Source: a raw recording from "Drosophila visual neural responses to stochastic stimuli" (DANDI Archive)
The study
The authors altered ion channel expression in single cell types of the motion-detection circuit in the optic lobe of living Drosophila and imaged neurons while the flies viewed visual stimuli. They ask how the timing of excitatory and inhibitory inputs to the direction-selective T4 and T5 cells relates to the speed tuning of motion detection. Mi1 is an excitatory medulla input to T4 (light edges).

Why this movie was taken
It is one recording of many, collected to measure Mi1 activity in control and manipulated flies. This female carries RNAi against a nicotinic acetylcholine receptor in Mi1. Mi1 expresses GCaMP6f (brighter when calcium rises; excitation 930 nm). One grey fluorescence panel; no structures are labelled. The clip is a 59.69 s excerpt (raw frames 3983-4762 of 11577), 4 raw frames averaged per movie frame, about 0.31 s apart at the stated 13 Hz (a series header says 3 Hz, taken to be an error). Smoothed by 1 px, fixed contrast, enlarged 2x; scale unknown. Stored frames appear already motion-corrected, so black margins and jumps can occur; bleaching was not corrected. What was shown during the clip is not stored; horizontal stripes or uniform flicker are probably stray stimulus light. The clip was not chosen for its content and may be uneventful.

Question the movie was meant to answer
Does the calcium signal of Mi1 neurons carrying this RNAi change over time during the visual-stimulus session, and if so where and how fast?

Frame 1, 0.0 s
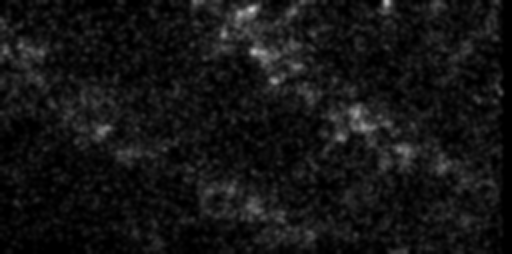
Mi1 neurons repeat once per column across the fly's medulla, and in other work each has arbors in layers M1, M5 and M9/10. Photoreceptors signal through L1, whose glutamate inhibits Mi1 via chloride channels. When light rises, L1 releases less glutamate and Mi1 is freed to depolarize; calcium then enters and its terminals release acetylcholine onto T4 dendrites in M10. L3 and other cholinergic cells also contact Mi1, so RNAi against a nicotinic receptor should weaken that excitatory drive, perhaps altering the size or timing of responses. Whether it does cannot be judged from this fly without controls.

Here the Mi1 arbors form two roughly parallel, broken bands separated by a darker zone, as expected if the plane cuts two medulla layers where Mi1 branches, with only thin neurites between. Which layers these are is uncertain. The patches along each band are probably arbors of neighbouring columns, with brighter spots perhaps being varicosities. GCaMP6f is dim in most of them and brighter in a few clusters of the stronger band, but one frame cannot separate higher calcium from more indicator or better focus. The neurons look near a low, uneven baseline, against which later rises can be judged.

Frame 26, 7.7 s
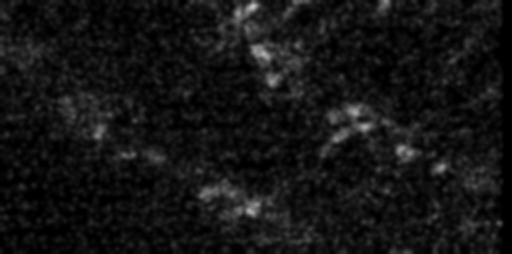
The Mi1 arbors fluctuate around their low baseline without a sustained, shared rise. The clearest excursion is early: several neighbouring columns in the weaker band brighten together at 0.9 to 1.2 s, are mostly dim again by 2.5 s, and repeat this more weakly at 3.4 to 4.0 s. That is brief enough for GCaMP6f transients, as would occur if L1 inhibition lifted and calcium entered the arbors. Around 5 s one group of columns in the stronger band stays bright while its neighbours fade; the upper ones recover from 7.1 s. Because each Mi1 samples its own point in visual space, such column differences could be visual responses.

Focus is a strong rival, since arbor outlines change along with brightness and processes at the field's edge flare with the 1.2 s event. One neurite slants from the bright cluster into the dark zone, reaching toward the weaker band at 5.2 s, which supports the earlier reading of two layers joined by neurites. With the stimulus unknown, neither stimulus locking nor an RNAi effect can be judged.

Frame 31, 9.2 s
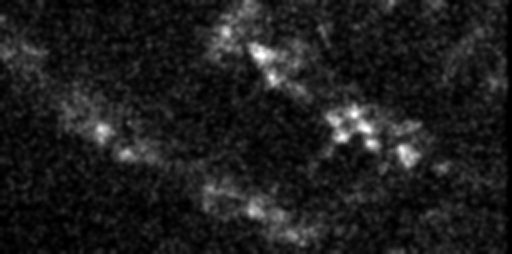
Mi1 neurons in many columns now show their first shared rise in this excerpt, and it spans both layers, but the columns join at different times. The upper arbors of the stronger band lead, brightening from 8.0 s and still climbing at 9.2 s, and parts of the weaker band also gain signal at 8.0 s, including the patch facing the right-hand cluster. The right-hand arbor group and its compact neighbour wait until 8.9 to 9.2 s, when they brighten abruptly and the weaker band's far end becomes strong.

A rise within one 0.31 s frame suits GCaMP6f reporting calcium entry during depolarization, while the slower upper build-up suggests repeated or prolonged input there. Brightening in both bands is what one would expect if depolarization spread along each Mi1 to its arbors in different layers. Light increasing over many columns could cause this by relieving L1's glutamatergic inhibition, but the stimulus is unknown.

Focus still competes: a lobe of the right-hand group and part of its neighbour become distinct only at 9.2 s. Stray light alone would not favour the arbors this strongly. Whether the rise lasts is not yet known.

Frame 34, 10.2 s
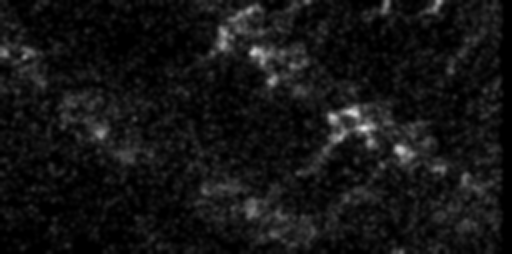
The shared rise in Mi1 proves brief: the arbors of the stronger band peak at 9.5 s, stay fairly bright at 9.8 s and are clearly dimmer by 10.2 s. The weaker band, already near its maximum at 9.2 to 9.5 s, fades over the same period, leaving only faint patches in most columns. A rise within a few tenths of a second and a fall over roughly 0.7 s suit a GCaMP6f transient, in which calcium entry stops and pumps and exchangers clear calcium while the indicator unbinds. Returning glutamate from L1 could end the depolarization, but this is a guess.

Focus probably shaped the rise: at 9.5 s the neurite from the right-hand cluster sharpens and others appear at the field's edge. These neurites remain visible through 10.2 s while the arbors dim, so the decline is harder to blame on focus alone. One transient cannot reveal an RNAi effect.

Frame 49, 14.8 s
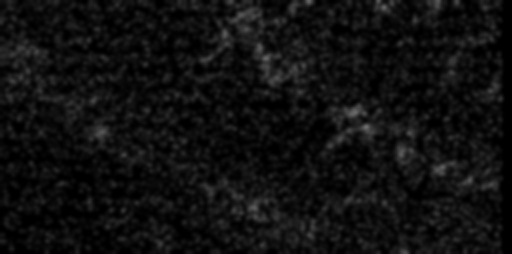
Mi1 neurons return to low calcium and mostly stay there, with no second rise of comparable size. The arbors of the right-hand cluster are already near baseline by 10.8 to 11.1 s, so most of the transient is over within about 1.6 s of its 9.5 s peak. Calcium clearance and GCaMP6f unbinding would fit this, with L1 inhibition probably holding the cells down or their excitatory drive staying weak.

The columns do not settle equally. The compact arbor beside the right-hand cluster stands out at 11.7 s and again at 12.9 s, the second time together with a brief, weak gain in the upper arbors and one weaker-band spot, then fades by 14.8 s, while the cluster itself stays dim. This could be local input to a few columns, but the arbor also changes shape. The cluster's neurite breaks up, sharpens at 12.3 to 12.6 s and is nearly lost at 14.2 s, so shifting focus explains such flicker equally well.

Both layers are very faint at 14.8 s. The faint stripes then are probably stray stimulus light, and no Mi1 rise accompanies them in this frame.

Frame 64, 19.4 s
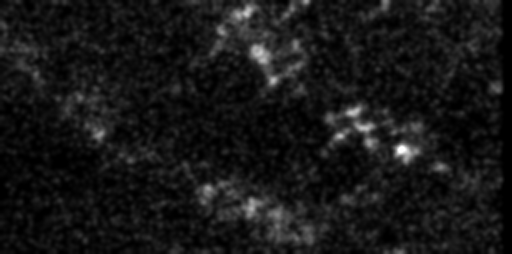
Mi1 neurons produce a second calcium rise shared across columns and both layers, about 10 s after the first. It is preceded by a smaller one at 16.6 to 16.9 s, when the compact arbor beside the right-hand cluster doubles in brightness, the upper arbors gain a little, and the near end of the weaker band follows. The tissue shifts sideways during those frames and processes at the field's edge flare, so movement may have made part of that event. From about 17.8 s the upper arbors stay somewhat raised. Between 18.5 and 19.4 s the compact arbor becomes the brightest, the right-hand cluster brightens, and several columns of the weaker band follow.

The dark zone between layers stays dark, so calcium in Mi1 explains this better than stray light. A light increment releasing many columns from L1 inhibition could produce it, but two large events cannot establish a stimulus rhythm. These RNAi-carrying cells can evidently still be recruited together; whether their response is weakened is unknown.

Arbors also sharpen at 19.4 s, so focus may exaggerate the rise.

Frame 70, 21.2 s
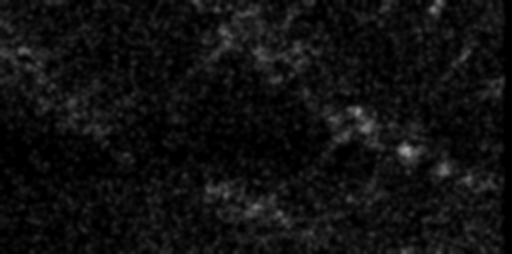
Mi1 neurons hold this second calcium rise for about half a second, then lose it across both layers. Arbors stay bright from 19.4 to 20.0 s, when the upper columns and one spot in the weaker band are near their strongest. They weaken at 20.3 s and most are dim by 20.6 s, so the fall takes about 0.6 s, much like the first. This suits calcium entry stopping, with clearance and GCaMP6f unbinding following; returning L1 glutamate is one possible cause. Faint background haze around 19.7 to 20.0 s could be stray stimulus light, but is too small to account for the bright arbors.

As before, the right-hand cluster's neurite remains visible at 20.6 and 20.9 s while its arbors are dim, so loss of focus alone does not explain the decline. The compact arbor and its outer neighbour keep more signal at 21.2 s than the upper columns, perhaps through different local input or resting calcium. Two brief, similar transients show repeatable recruitment, not an RNAi effect.

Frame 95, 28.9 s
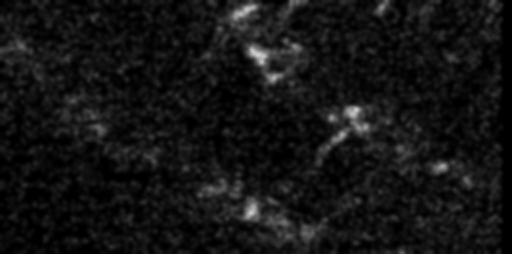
Mi1 neurons stay mostly low for several seconds, apart from one local event, then brighten in selected columns of both layers, about 9.5 s after the second rise began. The local event peaks at 24.0 s: the right-hand cluster becomes brighter than during the second rise, and the compact arbor and the weaker-band patch facing the cluster join, while the upper arbors barely change. Uneven calcium entry would fit, but the tissue shifts sideways from 23.7 to 24.6 s and haze covers the field at 23.7 s, so movement and stray light may contribute. Arbors are faint again by 25.2 s. At 26.5 s the cluster and one weaker-band spot gain signal without the upper columns. Between 27.7 and 28.9 s the upper arbors brighten strongly, and the cluster and that spot also rise.

The near-10 s spacing of three larger rises hints at a repeating stimulus releasing Mi1 from L1 inhibition, but that remains a guess. Recruitment is patchier this time: the compact arbor, brightest at 19.4 s, is now nearly lost, and the weaker band's far end barely changes.

Focus is a serious rival here, because the cluster's neurite and the upper arbors sharpen as they brighten. A following decline with outlines intact would favour calcium.

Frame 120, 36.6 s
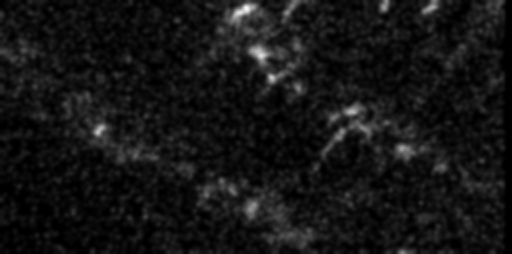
Mi1 neurons of the upper columns peak at 29.2 to 29.5 s and then lose calcium over more than 5 s, unlike the brief, shared falls of the first two rises. The decline is stepped: the upper arbors recover somewhat at 30.5 s, and at 32.9 s they brighten again together with the right-hand cluster, the compact arbor and the weaker band's far-end spot. Both layers are faintest near 35 s. That is slow for GCaMP6f decay after one short calcium entry, so input was probably prolonged or repeated.

Drift out of focus contributes less clearly. The cluster's neurite breaks up at 30.2 s and is faint at 31.4 s, but it is distinct again at 32.0 s and 33.2 s while the upper arbors stay well below their peak. The compact arbor gains signal at 30.8 s, so columns do not change together.

By 36.6 s arbors in both layers brighten again, now including a spot toward the weaker band's far end. Renewed depolarization could do this, but the neurite sharpens too, so focus probably helps. This rise comes about 7 s after the third peaked, early for a 10 s rhythm unless it keeps building.

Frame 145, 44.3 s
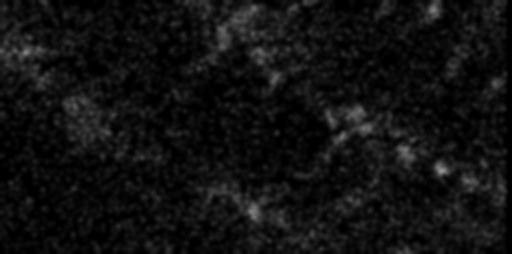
Mi1 neurons build this rise in two steps. At 37.5 s arbors across both layers flare for about one frame, with the patch facing the right-hand cluster and the far-end spot of the weaker band strongest; edge processes sharpen too, so focus may add to it. The upper columns then hold high calcium from 38.5 to 40.0 s, joined at 39.1 s by the far-end spot and the two outermost arbors of the stronger band. They dim sharply at 40.3 s, losing about half their gain within 0.31 s, and are mostly low by 42 s. Calcium entry that stops and is then cleared would explain the fall, perhaps with some movement.

The upper peak comes about 10 s after the third one, so a repeating stimulus that relieves L1 inhibition is plausible, though unproven.

Recruitment is uneven: the compact arbor peaks at 39.4 to 40.0 s with the upper columns, but the right-hand cluster gains little and then holds its signal to about 43 s. A weaker event at 41.5 s favours the weaker band. Columns may receive different input, but the far-end spot gives way to a diffuse patch after 40.6 s, so the plane has probably shifted. Later dimness therefore cannot be read as an RNAi effect.

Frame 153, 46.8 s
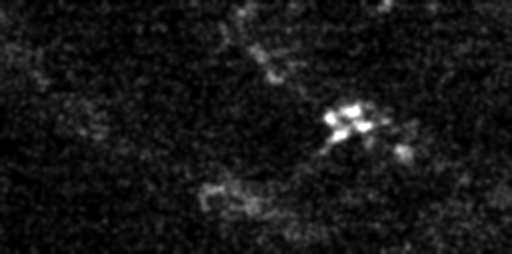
One Mi1 column, perhaps with its immediate neighbour, now produces the most local calcium rise so far. Between 46.5 and 46.8 s all four bright spots of the right-hand cluster flare together, already about as bright as in the first shared rise, and the compact arbor beside it gains less. The upper arbors barely change, and the weaker band's far end stays dim. The cluster's spots were already outlined from 45.5 s and keep their arrangement, so focus alone is a poor explanation, and synchronous calcium entry into varicosities of one arbor fits better.

The weaker-band patch toward which the cluster's neurite points also brightens, as expected if depolarization reaches both layers of the same Mi1; its hooked outline was seen in earlier rises. The tissue does shift sideways from 46.5 s, and the outer neighbours fade, so the flare comes with movement that could be the fly's own. A small bright feature in this column's visual field, or spontaneous or behaviour-linked input, could be the cause.

The broader brightening at 44.6 s, strongest at the weaker band's far end, came with sharpened edge processes and is less certain. This local flare comes about 7 s after the last peak, so it does not support the 10 s rhythm.

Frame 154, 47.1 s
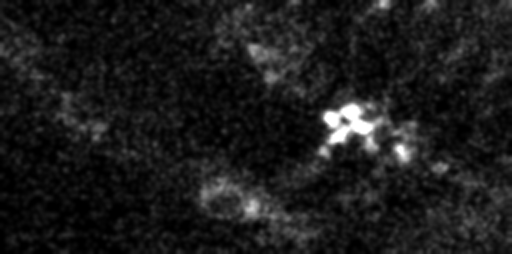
The right-hand Mi1 column keeps gaining calcium, so its local rise has now built for at least 0.6 s, and neighbouring columns have begun to join. The cluster's four spots now run together around a small dark gap, and a side branch and the first bead of its neurite also brighten. This supports one arbor filling with calcium through many varicosities, although clipped contrast hides the true peak and exaggerates the merging.

The compact arbor is clearly brighter, its outer neighbour reappears, and the upper arbors become more diffuse and gain a little. Probably light input or excitatory drive is strongest near the cluster's column and weaker around it. In the other layer, the facing patch gains a bright spot beside a ring-like outline, consistent with depolarization reaching both arbors of a column. The tissue is still shifted sideways, so these shape changes, the side branch and the faint far-end gain could partly reflect movement, but that alone would hardly explain so selective a flare.

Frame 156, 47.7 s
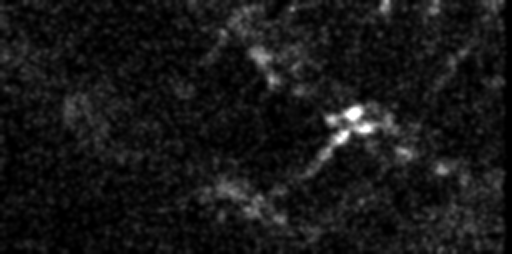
The right-hand Mi1 column has passed its calcium peak and begun to recover, losing roughly half of its gain within 0.6 s. Its four varicosities separate again by 47.4 s and shrink by 47.7 s, though the brightest still clip. Calcium entry has probably slowed, leaving clearance and GCaMP6f unbinding to dominate. The compact arbor also dims by 47.7 s, while its outer neighbour is brightest at 47.4 s and then weakens, so the neighbours' gain was brief and not quite synchronous.

The cluster's neurite instead keeps its signal and becomes a continuous process aimed at the facing weaker-band patch. Calcium spreading along it is possible, but unrelated processes near the field's edge sharpen too, and by 47.7 s the sideways shift has ended, so the plane may now include more of it. That may also explain why the leftmost varicosity fades most and why the facing patch loses its ring-like outline, which earlier rises showed in the same place and is therefore probably real arbor structure. Since the upper arbors hold their signal, the decline, like the flare, is mostly local.

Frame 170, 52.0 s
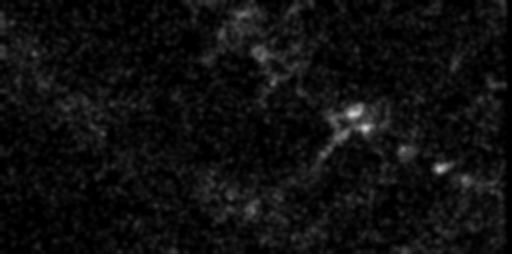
The right-hand Mi1 column recovers from its flare and is then recruited again together with the upper columns. Its varicosities dim from 47.7 to 48.9 s, suiting calcium clearance and GCaMP6f unbinding, while the upper arbors hold steady. From 49.2 to 49.5 s both rise at once, and the patch facing the cluster and the compact arbor join, so this peak is shared, though the weaker band's far end takes no part. The local decline just before argues against stray light and suggests that columns can receive different input.

The upper arbors fall back at 49.8 s, keep an intermediate level to 51.7 s and are faint by 52.0 s. Their peak comes about 10 s after the last one, continuing the earlier spacing. A repeating stimulus that relieves L1 inhibition is therefore more plausible, with the local flare probably a separate event.

The cluster brightens again at 51.1 s without the upper arbors, and its neurite nearly reaches the weaker-band patch, so focus probably contributes. That path strengthens the two-layer reading. At 52.0 s only the outer neighbour stands out more, perhaps from local input or movement of the plane.

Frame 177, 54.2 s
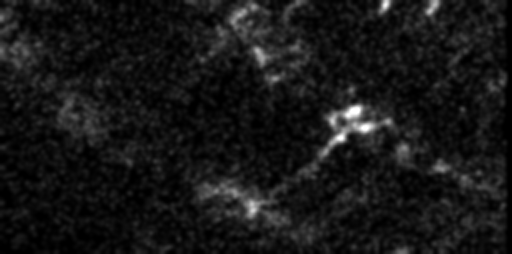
Mi1 neurons stay low for about 2 s, then the right-hand column brightens abruptly in both layers. Its varicosities are weakest near 52.6 s and only partly recover by 53.8 s, but at 54.2 s they flare together with the neurite and the facing weaker-band patch. The neurite can now be followed all the way to that patch, the clearest evidence here that both arbors belong to one Mi1, although overlapping processes are not excluded.

Depolarization spreading through the cell and admitting calcium in both arbors would fit this jump within one 0.31 s frame, too fast to show where it began. The upper arbors gain less, while the compact arbor and its outer neighbour do not join, so input is probably uneven across columns.

Focus is a strong rival: the neurite sharpens and processes at the field's edge flare in the same frame. This rise comes only about 5 s after the upper columns' last peak, outside the 10 s spacing.

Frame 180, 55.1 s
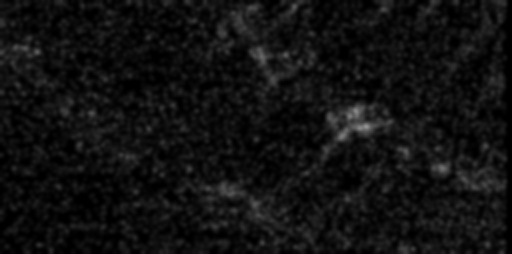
The right-hand Mi1 column loses this rise within about 0.9 s, and its two arbors do not fade in step. The facing weaker-band patch has already dropped sharply at 54.5 s, while two of the cluster's varicosities remain bright. One of these dims by 54.8 s, and the brightest holds until then before falling abruptly by 55.1 s. Calcium entry has probably stopped, leaving clearance and GCaMP6f unbinding. Varicosities may differ in how much calcium they took in or how fast they clear it, but clipping hides the true peaks.

The cluster keeps its overall outline and the near part of its neurite at 55.1 s, so a real calcium fall is likely. Focus probably contributes, though: the far half of the neurite breaks up by 54.8 s as processes at the field's edge fade, so the patch's early loss may be partly movement.

The upper arbors also weaken, while the outer neighbour changes little, so recovery, like the rise, is uneven across columns.

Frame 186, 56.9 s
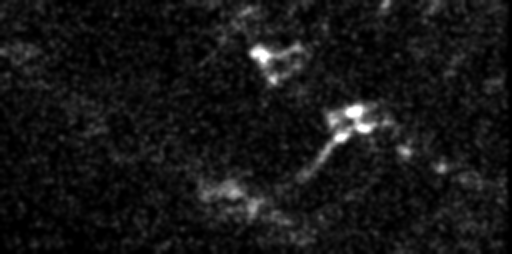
Mi1 neurons in the right-hand and upper columns enter a new calcium rise that builds over about 0.9 s and is still at its strongest at 56.9 s. After a weak flicker at 55.4 s, the right-hand cluster and its neurite gain signal by 56.3 s. The upper arbors follow sharply at 56.6 s, and the facing weaker-band patch brightens too. The cluster's lead of about one frame suggests slightly staggered input, perhaps a light increment reaching neighbouring columns in turn and relieving L1 inhibition.

The compact arbor and its outer neighbour gain little, and the weaker band's far end stays dim, so recruitment remains selective. Three of the cluster's varicosities brighten most, although clipping hides their peaks.

Focus is a weaker rival here: the varicosities and an edge process were already distinct at 55.7 to 56.0 s, while the arbors were dim. The neurite also gains most in its near part at 56.9 s while its far part changes little, as signal spilling from the filling arbor would do. This rise begins about 7 s after the last upper peak, early for the 10 s spacing unless it continues to build.

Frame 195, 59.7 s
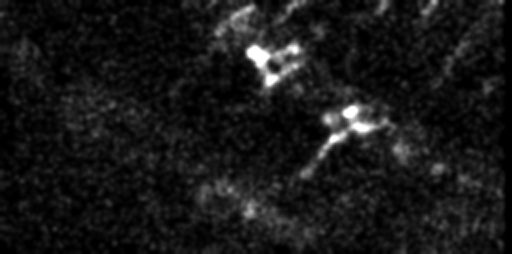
Mi1 neurons in the upper and right-hand columns hold calcium high to the end of the excerpt, about 3 s after this rise began. The upper arbors keep building, with both large varicosities and their linking branches strongest from 58.5 to 59.1 s, although clipping hides the exact peak. The right-hand cluster peaks near 57.5 s, dips at 58.2 s, recovers and is only slightly weaker at 59.7 s. GCaMP6f signal fell within about a second after earlier brief rises, so calcium entry probably continues or repeats here. Prolonged relief from L1 inhibition would allow this; in other flies Mi1 answers a sustained light with a peak and then a plateau (PMC13211874).

The facing weaker-band patch fades from 57.5 s, is lowest at 58.2 s with the cluster, recovers by 58.8 s and weakens again by 59.7 s, while the compact arbor and its outer neighbour only flicker. Edge processes sharpen late, so movement probably contributes to these differences.

Because the rise kept building, its upper peak falls about 9 s after the last, loosely supporting the recurring spacing. Mi1 calcium clearly changes, often within a second and unevenly across columns, but a stimulus record and controls are needed to judge the RNAi.

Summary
Mi1 neurons carry light-increment signals from the outer medulla to T4. In other work, rising light reduces L1's glutamatergic inhibition, so Mi1 depolarizes and calcium enters its arbors. Here GCaMP6f reports calcium in repeated columns of Mi1 arbors in two layers, joined in one column by a neurite that can be followed across at 54.2 s.

Shared rises at 9.2-9.5 s and 19.4-20.0 s involved both layers and faded within about 1-2 s. Later rises were patchier: a peak at 29.2-29.5 s with a stepped fall over more than 5 s; a brief two-layer flare at 37.5 s, then high upper columns from 38.5 to 40.0 s; and a rise at 49.5 s shared by the upper and right-hand columns. The right-hand column flared mostly alone at 46.5-47.7 s and rose again at 54.2 s. From 56.3 s the upper and right-hand columns rose and stayed high to the end. Between events most arbors were dim, as at 14.8 and 35 s. Calcium entry followed by clearance probably explains the brief events, while movement of the tissue altered many arbor outlines.

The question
The movie answers this partly. Mi1 calcium very probably changes, with no overall decline over the minute. The right-hand column rises within 0.3-0.9 s and the upper columns often over 1-2 s; most brief rises fade within about 0.6-2 s, whereas the last is still high after 3 s. The early changes span both layers (9.2-10.2 and 19.4-20.6 s). The largest later ones are in the right-hand column (46.5-47.7 and 54.2-55.1 s) and the upper columns (56.6-59.7 s). A slower change accompanies these: after 49 s the right-hand column's typical signal is about 1.5 times its level before 46 s, while the weaker band's far end is about 30% dimmer, through raised calcium or a lasting shift of the plane. Movement and clipped contrast make amplitudes unreliable. Without the stimulus record, these changes cannot be called visual responses. One control fly shows similar two-layer, patchy rises, so nothing here is evidently peculiar to the receptor RNAi, but one fly cannot exclude an effect.

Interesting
1. Upper-column peaks recur about every 10 s (9.5, 20.0, 29.2, 39.7, 49.5 and about 58.5 s). A similar 10-11 s recurrence appears in the control fly and in the flies with dominant-negative eag or Shaker, though not clearly in two other RNAi flies. Mi1 is probably following a repeating element of the stimulus, although an internal or movement rhythm is possible. Confidence is moderate. Aligning the full recordings to the stimulus log, and imaging in darkness, would test it.

2. The right-hand column flares mostly alone at 46.8-47.1 s while the tissue shifts sideways. Smaller local rises in or beside it at 16.6-16.9 and 24.0 s coincided with similar shifts. The arbor keeps its outline at 47 s and dims after the shift ends, so calcium probably rose there; the fly's own movement may drive this column, or bring it into the plane. I am fairly confident that the flare is local, but not of its cause. Recording behaviour, and a calcium-insensitive marker, would separate these.

3. After 54.2 s the weaker-band patch facing the right-hand column fades before that column's varicosities. Calcium entry or clearance may differ between layers of one Mi1. Confidence is low, because the neurite also leaves focus. Fast volumetric imaging of single labelled Mi1 cells, with a calcium-insensitive marker and a voltage indicator, would test it.

